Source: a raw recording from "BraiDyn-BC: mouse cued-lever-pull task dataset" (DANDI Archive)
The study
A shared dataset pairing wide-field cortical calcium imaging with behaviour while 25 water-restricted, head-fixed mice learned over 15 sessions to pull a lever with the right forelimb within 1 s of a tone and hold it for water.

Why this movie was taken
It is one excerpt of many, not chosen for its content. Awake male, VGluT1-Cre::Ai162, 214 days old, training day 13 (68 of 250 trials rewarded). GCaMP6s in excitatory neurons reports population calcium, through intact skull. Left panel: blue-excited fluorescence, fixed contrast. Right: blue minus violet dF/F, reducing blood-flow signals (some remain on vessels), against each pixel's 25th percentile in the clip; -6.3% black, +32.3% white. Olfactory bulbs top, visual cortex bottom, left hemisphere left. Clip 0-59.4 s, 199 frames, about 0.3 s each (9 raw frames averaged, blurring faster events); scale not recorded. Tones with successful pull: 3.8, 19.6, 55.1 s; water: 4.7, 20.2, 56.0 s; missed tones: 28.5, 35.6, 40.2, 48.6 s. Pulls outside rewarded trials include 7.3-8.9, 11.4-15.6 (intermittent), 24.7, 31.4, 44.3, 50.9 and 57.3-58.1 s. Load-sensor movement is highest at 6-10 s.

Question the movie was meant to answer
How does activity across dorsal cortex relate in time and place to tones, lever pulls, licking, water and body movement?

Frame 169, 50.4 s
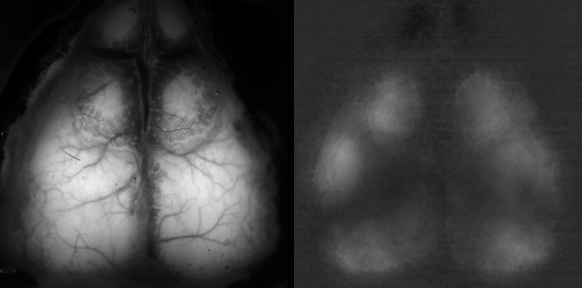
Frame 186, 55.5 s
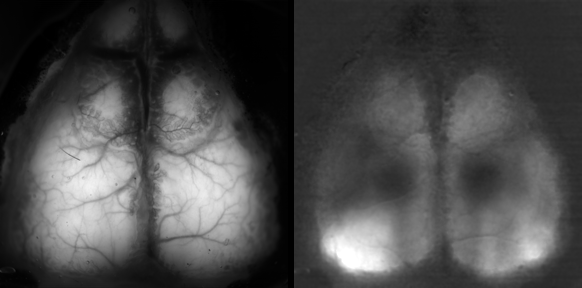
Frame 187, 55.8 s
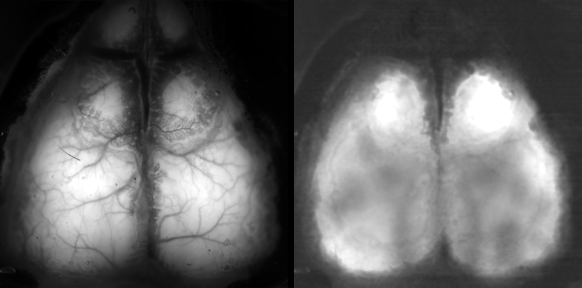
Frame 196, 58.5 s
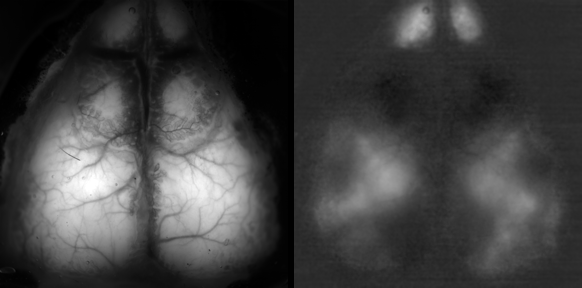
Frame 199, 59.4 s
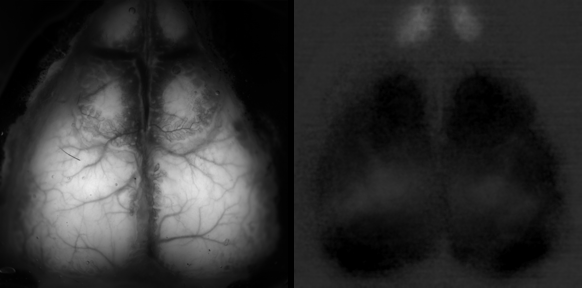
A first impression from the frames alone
Left-dominant visual cortex surges after the tone and one frame ahead of the strongest frontal burst. Seen: visual cortex is near reference at 55.2 s and very strong at 55.5 s, about 0.4 s after the tone and before the logged pull (55.9 s) and lick (56.2 s). Frontal cortex peaks one frame later. In most other bursts visual cortex is at or below reference. Inference: an eye opening or movement, an unlogged light or visual change on the right side, or a tone-linked attention shift. Lever and lick feedback are excluded by timing. It is a single event of this size.

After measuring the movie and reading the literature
Sudden visual-cortex surge just before one lever pull
Once in this clip, about 0.4 s after a tone and just before the mouse pulled its lever, activity in the visual areas of both hemispheres jumped; ten smaller visual jumps in the other movies had no tone just before them, so a tone response is unlikely, but the cause (perhaps an eye movement) was not tested.

The cause of this event could not be tested: eye and face video, which would decide it, were not available. What follows separates what is seen from what is inferred.

Seen. From 55.5 s the visual areas of both hemispheres brightened within one 0.3 s frame, the left region from 2.3 to 27.9% and the right from 0.4 to 18.0%, while frontal cortex changed by 2-3%. In the next frame, which contains the logged pull, frontal cortex reached about 30%. The next largest one-frame rise of left visual cortex in the clip is 6.8%. The unclipped raw panel shows the same step; there is no image shift, no simultaneous rise outside the brain and no matching violet-like change. Averaging nine raw frames could blur the true delay, so 'one frame ahead' means only that visual cortex was first by some part of 0.3-0.6 s; averaging, the baseline or the excerpt could not create a localized step. The excerpt does limit the count: it holds three rewarded tones of 68.

The left bias is smaller than reported and equals the clip's usual imbalance. Visual cortex had already risen about a second before the tone and fell in the frame 0.1-0.4 s after tone onset.

Is it tied to the tone or the pull? A visual-selective jump of at least 6% followed 1 of 14 answered tones and 0 of 21 unanswered tones (too-short pulls included), and preceded 1 of 17 cued and 0 of 55 uncued pulls in six movies. Against my reading, answered tones show a slower mean visual rise of about 3% even without this event (p = 0.06 and 0.03), and on that measure this event is not exceptional. A tone-linked contribution on hits is thus open.

Does the kind recur? Ten of 11 such jumps had no tone in the preceding 0.9 s, which meets the first reader's refutation of a tone-specific account. But eight come from two other mice, only one weak example is from this mouse, the number falls from 15 to 3 as the threshold rises from 4 to 10%, and none of the ten shows a comparable frontal burst. All 11 include a midline rise; a somatosensory dip is not shared.

Inferred. The pattern is compatible with an eye movement, lid opening or arousal change that fell by chance between tone and pull; I put this at 55%. V1 responds to saccades in head-fixed mice even without retinal input (PMC9534749), the nearest paper that I opened. The parts of the dataset paper that I read do not report such events. What is left as new is one wide-field example of unproven cause, of low interest until eye video is checked.

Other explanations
Tone-linked orienting, engagement or preparation on answered tones, about 25% (a tone-evoked eye movement belongs here). For: excluding this event, hits average +2.9% (n=6, same mouse, p=0.06) and +2.8% (n=7, three-mouse set, from two mice with hits, p=0.03) above random times, misses about 0 (n=8 and 13); on that slow measure this event scores only 5.6% and two other hits score higher (7.0, 6.4). Against: a visual-selective jump >=6% follows 1 of 14 hits and 0 of 21 misses, and precedes 1 of 17 cued and 0 of 55 uncued pulls. The slow measure can include pull activity.
Direct sensory response to the tone, about 5%: activity fell 0.1-0.4 s after tone onset, and misses show no mean change.
Sight of the right forelimb starting to move, about 5%: body video needed; the left bias is ordinary for the clip.
Unlogged light seen by the mouse, about 5%: no task light is described; not excluded.
Light leak, motion, blood flow, splice or averaging, about 2%: background peaks at 187 with total brain signal, not at 186.
Other, including aberrant discharge, about 3%: the authors report none in these mice.

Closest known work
Nearest opened: PMC9534749 (passages). Same: V1 activation without an external stimulus, tied to saccades, also with retinas silenced by TTX. Differs: electrodes, V1 only, eyes tracked. Left as new: a whole-cortex view of one abrupt bilateral visual-first event that runs into a cued pull, with no eye data, so even the match to saccades is unproven.
PMC10506534 (opened, passages): saccade-responsive neurons across mouse visual areas by two-photon imaging; cells, no frontal cortex.
PMC9905016 (opened, passages): V1 activity after sounds explained by small movements; passive listening, averages.
PMC8747496 (opened, passages): sound and touch evoke saccades in head-fixed mice, mostly within 100 ms; no cortical imaging.
PMC6510533 (opened, passages): wide-field activity is largely bilateral, less so in monocular V1; visual detection task.
PMC8186564 (abstract only): visual then motor cascade after visual evidence; driven by a visual stimulus.

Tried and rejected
Light leak or flash, image motion, display clipping and blood flow as sources. Event-specific left dominance. Visual-before-frontal as the usual order: in this clip the cross-correlation is highest with frontal leading by 0.6-0.9 s, the edge of the range tested. Visual jump as a regular step before pulls: 1 of 72 pulls. Withdrawn from my first draft: that the hit average is 'a tenth of the surge' (different measures; on the same measure it is about half), that the maps are 'near-identical', and that a somatosensory dip is shared (2 of 11). Limits: ROIs set on the main movie and not re-registered per mouse; dF/F baselines differ by clip; event times are label times, assumed to be bin starts. Searches for wide-field saccade or blink maps in mice found no direct match.

